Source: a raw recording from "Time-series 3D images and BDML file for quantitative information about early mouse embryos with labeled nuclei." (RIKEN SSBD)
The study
Fifteen ICR mouse embryos with fluorescent histone H2B were imaged in 3D every 10 min for about 3.5 days from the pronuclear stage, to develop a method for segmenting nuclei. Eleven carry H2B-mRFP1; four, imaged under different conditions, carry H2B-mCherry.

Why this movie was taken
It is one of the four H2B-mCherry recordings, not chosen for any event. It shows one living preimplantation embryo (Slc:ICR) in culture, by confocal microscopy with a 20x oil lens; no treatment is recorded. Grey is H2B-mCherry, marking chromatin (nuclei, mitotic chromosomes, polar-body chromatin); cell outlines are unlabelled. Single panel, 11 frames, 8 h 20 min apart, 0 to 83 h 20 min after imaging began (times inferred from file numbers; time since fertilisation unknown). Only every 50th time point is present, so whole divisions can fall between frames and single nuclei cannot be reliably followed. Each frame is a maximum projection of 51 planes 2 µm apart, so nuclei at different depths can overlap. Lightly smoothed and enlarged to 0.2 µm per pixel; field 90 x 91 µm. Fixed contrast (gamma 0.55, brightest spots clipped), no bleaching or drift correction.

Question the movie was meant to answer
How do the number, size, brightness and arrangement of labelled chromatin bodies compare across the sampled times?

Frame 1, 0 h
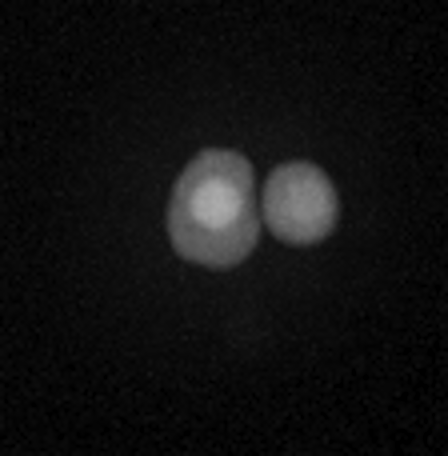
This is a one-cell mouse embryo, probably late in its first interphase, with the two parental genomes still in separate pronuclei. In mouse zygotes generally, egg and sperm chromatin decondense into pronuclei that replicate DNA and move together near the cell centre. Their envelopes then break down and the chromosomes meet on the first mitotic spindle. Later cleavages split the egg's cytoplasm without overall growth, then cells compact, polarise and form a blastocyst of trophectoderm and inner cell mass. H2B-mCherry joins nucleosomes, so it reports chromatin, and sampling every 8 h 20 min will show how nuclear number, size and arrangement change through this programme.

Two large, smooth bodies lie side by side, about 19 by 25 µm and 15 by 17 µm, with no condensed chromosomes, which fits apposed interphase pronuclei. The larger is probably paternal, since the sperm-derived pronucleus is usually bigger in mouse, but nothing here labels parental origin. A brighter round region about 10 µm across lies over the larger pronucleus, and the smaller one also brightens toward its middle. The bright region is most likely a nucleolus precursor body holding excess tagged histone, because many small precursor bodies usually fuse into one large body per mouse pronucleus [PMC6101414], and the same bright body recurs in pronuclei of three companion embryos. A separate, extremely faint disc away from the pronuclei is a better candidate for polar-body chromatin. The unlabelled cytoplasm stays dark, so most detectable H2B is already nuclear.

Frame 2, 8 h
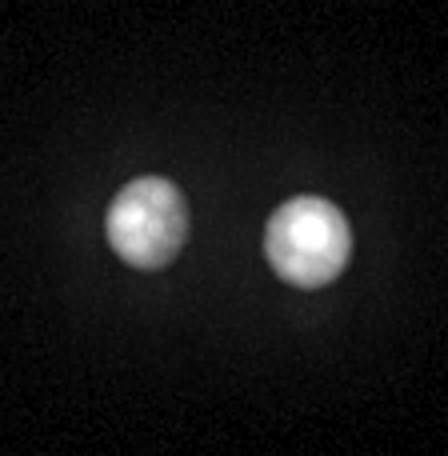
The embryo has most likely completed its first cleavage and is now two cells, each with one interphase nucleus. The unequal, touching pronuclei have given way to two nearly matched nuclei, about 17 by 19 µm, whose centres lie roughly 32 µm apart instead of 17. Apposed pronuclei do not normally move apart again, so a mitosis and reformation of two nuclear envelopes probably happened between samples, although neither the spindle nor a cell boundary was seen.

Both nuclei are brighter than the pronuclei were, so they contain more H2B-mCherry, probably because tagged protein was still being made and imported. Several rounded bright bodies now lie within the nuclear outlines, one especially large and bright. Their presence in both nuclei favours nucleolus precursor bodies holding tagged histone. An overlying polar body is a poor explanation for the largest, because a projection keeps only the brightest plane and chromatin as faint as the probable polar body at 0 h would vanish against a nucleus. Major genome activation occurs at this stage in mouse, but H2B cannot report it.

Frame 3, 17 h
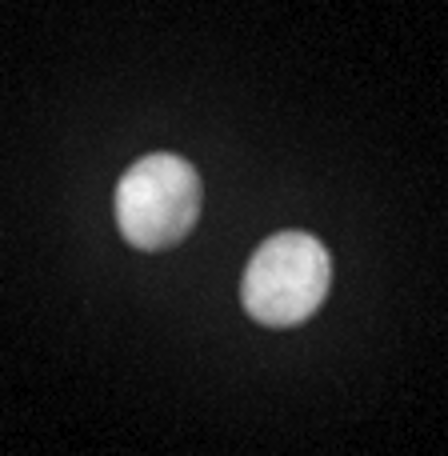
The embryo is still at the two-cell stage, and both nuclei remain in interphase. A second cleavage would leave four nuclei, but there are still two, with smooth outlines and no condensed chromosomes. This fits the mouse two-cell cycle, which in other work lasts close to a day, mostly in a long G2. The nuclei have grown slightly, to about 18 by 20 µm, as expected with continued import, although orientation alone could alter their outlines this much.

H2B-mCherry is now more evenly spread. The brightest compact body is gone, the smaller rounded ones have faded into a fine mottle, and one nucleus keeps a weaker bright patch. Tagged histone has probably left nucleolus precursor bodies as they matured, or joined replicated chromatin. The change happens in both nuclei, and a companion embryo evens out over the same interval, so a polar body that moved away is a less likely explanation. The nuclei remain about 30 µm apart, but the line joining them has turned roughly 25°, probably by embryo rotation.

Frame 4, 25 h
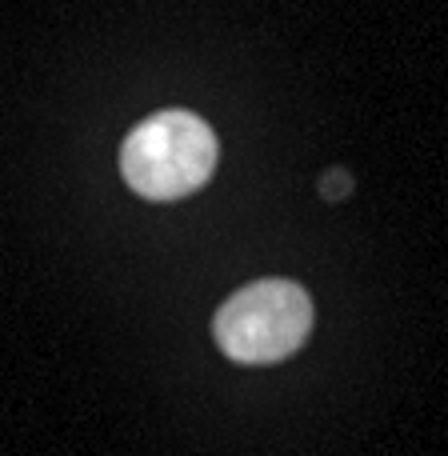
The embryo is still at the two-cell stage. It has spent at least 17 h with two smooth interphase nuclei, which fits the long mouse G2. The nuclei measure about 20 by 18 µm, little changed, and have no condensed chromosomes, so mitotic entry has not begun. Their projected spacing rises from about 30 to 38 µm and their axis turns another 30°. Rotation bringing them more nearly into one plane could explain both, though nuclei may also have moved within their cells.

A dim round body about 7 µm across now lies beside the pair, near the plane midway between them. It is probably the second polar body's nucleus, turned out from over a blastomere nucleus. In mouse, that polar body often sits by the cleavage furrow.

A compact, clipped, two-lobed bright body also appears over one nucleus, where the weaker patch was at 17 h, and the other nucleus has a weaker focus. Dense chromatin or tagged histone inside the nuclei is the likelier reading: in mouse, chromocentres begin to gather at the late two-cell stage [PMC7348780], and a companion embryo shows several bright lobes in its two-cell nuclei now. The visible polar-body nucleus is far too dim to cause it, although a second, condensed polar body at another depth cannot be excluded.

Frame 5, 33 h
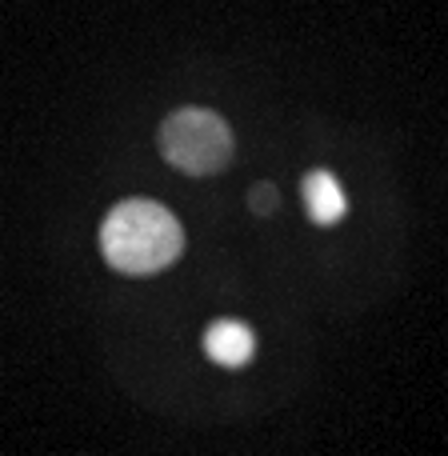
The embryo has gone through its second cleavage and is now most likely at the four-cell stage, with its blastomeres out of step. Two nuclei, about 15 and 17 µm across, are smooth and finely mottled, so they are already in interphase. The other two are compact and very bright, about 10 by 12 µm. They are probably sisters that have just left mitosis, their chromatin still dense and their nuclei not yet swollen by import. A faint glow fills cell-sized areas around these two, fitting unbound tagged histone awaiting import, though blurred light could contribute. Such asynchrony is common in mouse cleavage, but neither spindle was seen. Depth may explain why one interphase nucleus is dimmer.

The dim body, about 7 µm across, persists through the division, supporting its identity as a polar-body nucleus. The two-lobed bright body is no longer visible as a separate object, so the condensed polar-body reading loses ground, unless it overlies a clipped nucleus.

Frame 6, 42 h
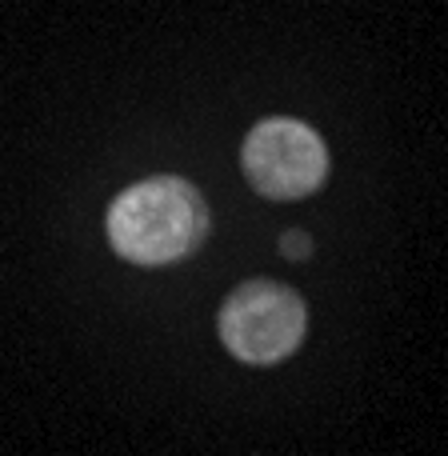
The embryo is most likely still at the four-cell stage, now with all its nuclei in interphase. Three outlines are separate, but the largest, about 21 by 18 µm, contains a second curved edge with a dimmer crescent beyond it, so it is probably two nuclei overlapping at different depths. A non-planar four-cell arrangement, common in mouse, makes this likely.

No compact, clipped nuclei remain, and the separate ones measure about 17–18 µm. The two post-mitotic nuclei have therefore decondensed and swollen by import, spreading their H2B-mCherry through roughly four times the volume, which explains much of the dimming. The cell-sized glow has gone too, as expected if free histone was imported. Darker patches beside brighter chromatin probably mark developing nucleoli excluding H2B, unlike the bright bodies at 8 h.

The dim body persists at about 7 µm, still fitting a polar-body nucleus. The two-lobed body remains absent with no clipped nucleus left to hide it, further weakening a lasting condensed polar body.

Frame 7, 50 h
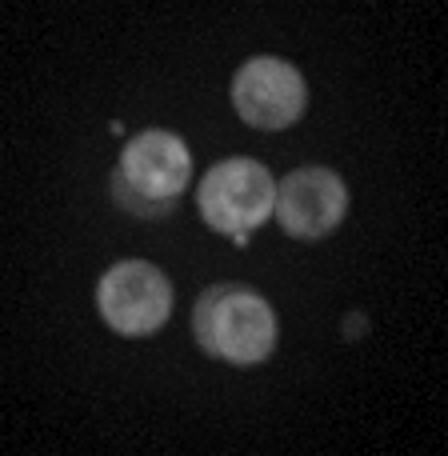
The embryo is now most likely at the eight-cell stage, with its third cleavage complete and all nuclei back in interphase. Six sharp nuclei are visible, with two dimmer outlines partly hidden behind two of them, making eight. All four blastomeres therefore probably divided between samples. No compact chromatin remains, so the lag seen at 33 h either narrowed or fell between samples.

Nuclei now measure about 13–16 µm rather than 17–18, as expected when cleavage halves each cell without overall growth. H2B-mCherry is only slightly less concentrated in most of them than at 42 h, so each smaller nucleus carries less in total, which fits daughters sharing a limited pool; depth probably explains the dimmest. Dark central patches, probably nucleoli excluding H2B, are clearer.

Two new bodies about 3 µm across lie outside the main nuclei, one touching a nucleus. These are probably micronuclei from chromosomes missegregated at this division. In other work on mouse embryos with H2B-mCherry, 66 of 231 formed micronuclei by the third mitosis [PMC6972754]. Polar-body fragments remain possible. The dim polar-body nucleus persists, fainter and now peripheral. Compaction cannot be judged without cell outlines.

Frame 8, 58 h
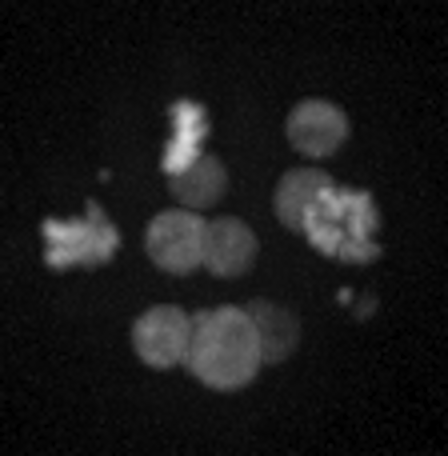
The embryo is midway through its fourth cleavage, from eight cells toward sixteen, and its blastomeres are clearly out of step. Three are in mitosis. One has a compact bright bar about 14 by 6 µm, a metaphase plate seen edge-on. Another has an open rosette of chromosomes, in prometaphase or a plate viewed end-on. The third has a blocky mass, probably a tilted plate, with a dim spur that could be an unaligned chromosome. Condensation concentrates H2B, making them outshine dimmer interphase nuclei.

Seven smaller nuclei, about 12–13 µm, and a partly hidden eighth are probably daughters of four completed divisions. One larger nucleus, about 15 by 17 µm, probably belongs to a blastomere yet to divide, giving twelve cells. The bar lies roughly radially, suggesting a tangential spindle that would leave both daughters outside, though depth is unresolved.

Two 3 µm bodies remain outside the nuclei. One now lies beside the polar-body nucleus, so a polar-body fragment is possible, but it is about three times as bright and would have to be more condensed. The polar-body nucleus is slightly brighter than at 50 h, so its earlier fading was probably partly depth.

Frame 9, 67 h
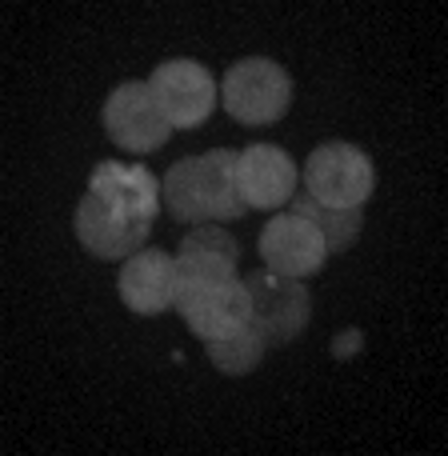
The embryo has largely finished its fourth cleavage and is now at about the sixteen-cell stage, with one cell already in mitosis again. I count about 15 to 17 nuclei, with overlap leaving the total uncertain. The three mitotic figures from 58 h are gone, so those blastomeres have probably divided. Most nuclei are smooth interphase bodies about 12–14 µm across.

One cell has an irregular, open mass of condensed chromatin about 13 µm wide, probably in prometaphase or with its plate tilted. Its chromosomes have roughly 60% of the brightness of the open rosette at 58 h. That fits tagged histone shared out at the fourth division, so this cell is probably leading the fifth cleavage; replication adding untagged histone, depth and bleaching could contribute, and a lagging eight-cell blastomere is not excluded.

The fourth cleavage can produce the first inner cells in mouse, but the projection cannot show which central nuclei are enclosed. No nucleus-free cavity is evident, although nuclei above or below a small cavity would hide it here.

The polar-body nucleus is clearer again, continuing its recovery from the low at 50 h, which was probably partly depth. Neither tiny body now lies beside it, weakening the polar-body-fragment reading.

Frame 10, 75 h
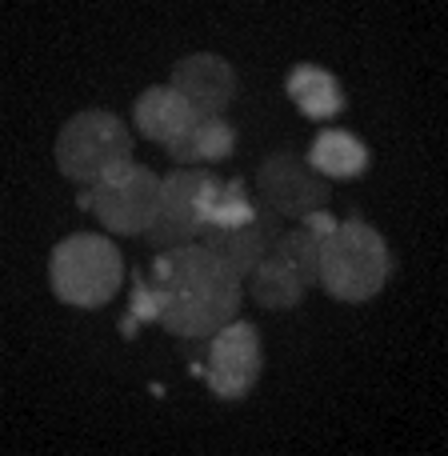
The embryo is probably in its fifth cleavage, moving unevenly from about sixteen cells toward thirty-two. Two compact, bright nuclei about 10 µm across, only 13 µm apart, are probably sisters from a recent division: each carries roughly half the label estimated for a typical nucleus at 67 h, so compaction makes them bright rather than extra histone. A central cell holds a jagged chromatin mass about 12 µm wide with projecting arms, fitting prometaphase or a plate with unaligned chromosomes. I count roughly 17 to 20 large chromatin bodies, so many cells have yet to divide.

Chromatin damage or missegregation has probably increased. A spurred, irregular clump with satellite pieces lies beside one nucleus, and several other 3–8 µm bodies have appeared. Micronuclei, abnormal mitosis or apoptotic fragments could each explain them. The polar-body nucleus can no longer be told apart from these.

Several dim interphase nuclei now reach 14–18 µm, up from 12–14, against the usual shrinkage. G2 growth, flattening in outer cells or failed division are possible. The nuclear cluster widens from about 59 to 67 µm across. No clear cavity shows, but nuclei above and below a cavity would cover it in projection, so early cavitation is not excluded.

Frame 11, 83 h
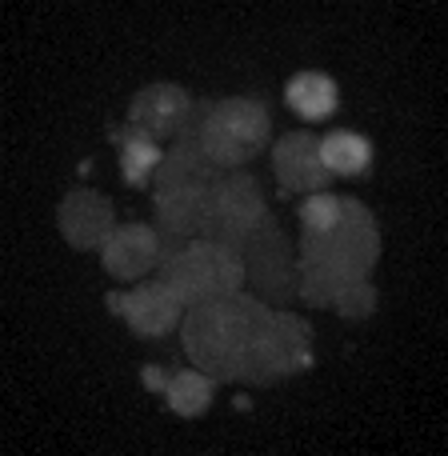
The embryo is still short of a clear 32-cell stage, and its cleavage has probably become slow and uneven. I count roughly 17 to 20 large chromatin bodies, about as at 75 h, though overlap among dim central nuclei could hide several. Some cells probably did divide, since nuclei along one flank now measure about 11 µm rather than 13–15, and the central jagged figure is gone. Elsewhere two dim outlines reach about 18–19 µm, either enlarged undivided nuclei or overlapping ones.

A compact bright pair is again present, still about 9–10 µm across and 13 µm apart, now with clearer dark, probably nucleolar patches. If these are the same nuclei, they are sisters that failed to expand after dividing. Their estimated label is no higher than at 75 h, so compact chromatin, not retained histone, keeps them bright; arrested, excluded or dying cells would all fit.

An irregular bright clump and scattered 3–5 µm bodies could be abnormal mitosis, micronuclei or dying-cell chromatin. No blastocyst cavity can be recognised, although mouse embryos usually cavitate by about this age; a projection can hide one behind overlying nuclei. Missegregation is a plausible cause of any delay: in other work, embryos that formed micronuclei by the third mitosis reached blastocyst in 35 of 66 cases, against 55 of 57 with normal segregation [PMC6972754]. Culture and imaging stress could also contribute, since three companion embryos show no clear cavity at this time either.

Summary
A preimplantation mouse embryo divides its egg cytoplasm into smaller cells without overall growth, copying and packaging its chromatin each cycle. H2B-mCherry follows that chromatin. At 0 h the embryo had two apposed pronuclei. By 8 h it was most likely two-celled, and it kept two interphase nuclei through 25 h, fitting the long mouse two-cell cycle. A probable polar-body nucleus was clear from 25 to 67 h, with an extremely faint candidate already at 0 h. At 33 h the embryo had four nuclei out of step, two apparently just out of mitosis; by 42 h these had swollen to interphase size. It probably reached eight cells by 50 h, was in its fourth cleavage at 58 h with three mitotic figures, and had about 15–17 nuclei at 67 h. It then probably slowed: 75 and 83 h each showed roughly 17–20 large bodies, with mixed nuclear sizes and many chromatin fragments. No blastocyst cavity could be recognised, but a projection can hide one. Missegregation or culture and imaging stress could explain a delay; three companion embryos also lack a clear cavity at 83 h, so shared conditions may contribute.

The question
Partly answered. Large chromatin bodies rose from two (0–25 h) to four (33–42 h), probably eight (50 h), about twelve (58 h), 15–17 (67 h) and 17–20 (75–83 h). Interphase nuclei shrank from roughly 17–20 µm at two cells to 12–14 µm at 67 h, then spread to about 9–19 µm. They brightened after 0 h, were dimmer by 42 h, changed little to 50 h and dimmed again from 58 h, with mitotic or compact chromatin standing out at 33, 58, 67, 75 and 83 h. Nuclei went from a pair to a broad cluster about 65 µm across. Counts are clear through 33 h and inferred from overlap at 42 and 50 h. Later overlap, depth and uncorrected bleaching limit counts and brightness, and sparse sampling hides most divisions.

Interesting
1. Small chromatin bodies outside nuclei first appear at 50 h and become numerous at 75–83 h. They could be micronuclei that precede the slowdown, or polar-body or apoptotic fragments. In other work, micronuclei by the third mitosis cut blastocyst formation from 55 of 57 to 35 of 66 embryos [PMC6972754]. Confidence is moderate that they are abnormal, low on origin. The full 10-min stacks could trace each to its division; lamin, centromere and cleaved-caspase staining could identify them.

2. Two compact bright nuclei, 13 µm apart, look alike at 75 and 83 h, while several others are large and dim. Each of the pair holds roughly half the label estimated for a nucleus at 67 h, so they may be sisters of a fifth division that never expanded, in arrested, excluded or dying cells. The large nuclei may be polyploid, undivided or flattened outer ones, though overlap could enlarge outlines. Confidence is low to moderate. Lineage tracking, a membrane marker, DNA content and CDX2/SOX2 staining would test this.

3. Bright bodies lie over nuclei at 0, 8 and 25 h, then vanish by 42 h. At 0 h one also occurs in pronuclei of all three companion embryos. Nucleolus precursor bodies holding surplus tagged histone are the likeliest source at 0 and 8 h, and gathering dense chromatin is possible at 25 h; the visible polar-body nucleus is too dim to account for them. Confidence is moderate that they are intranuclear, low on which structure. Single optical planes with a nucleolar marker, and a lower dose of the tagged histone, would separate these.

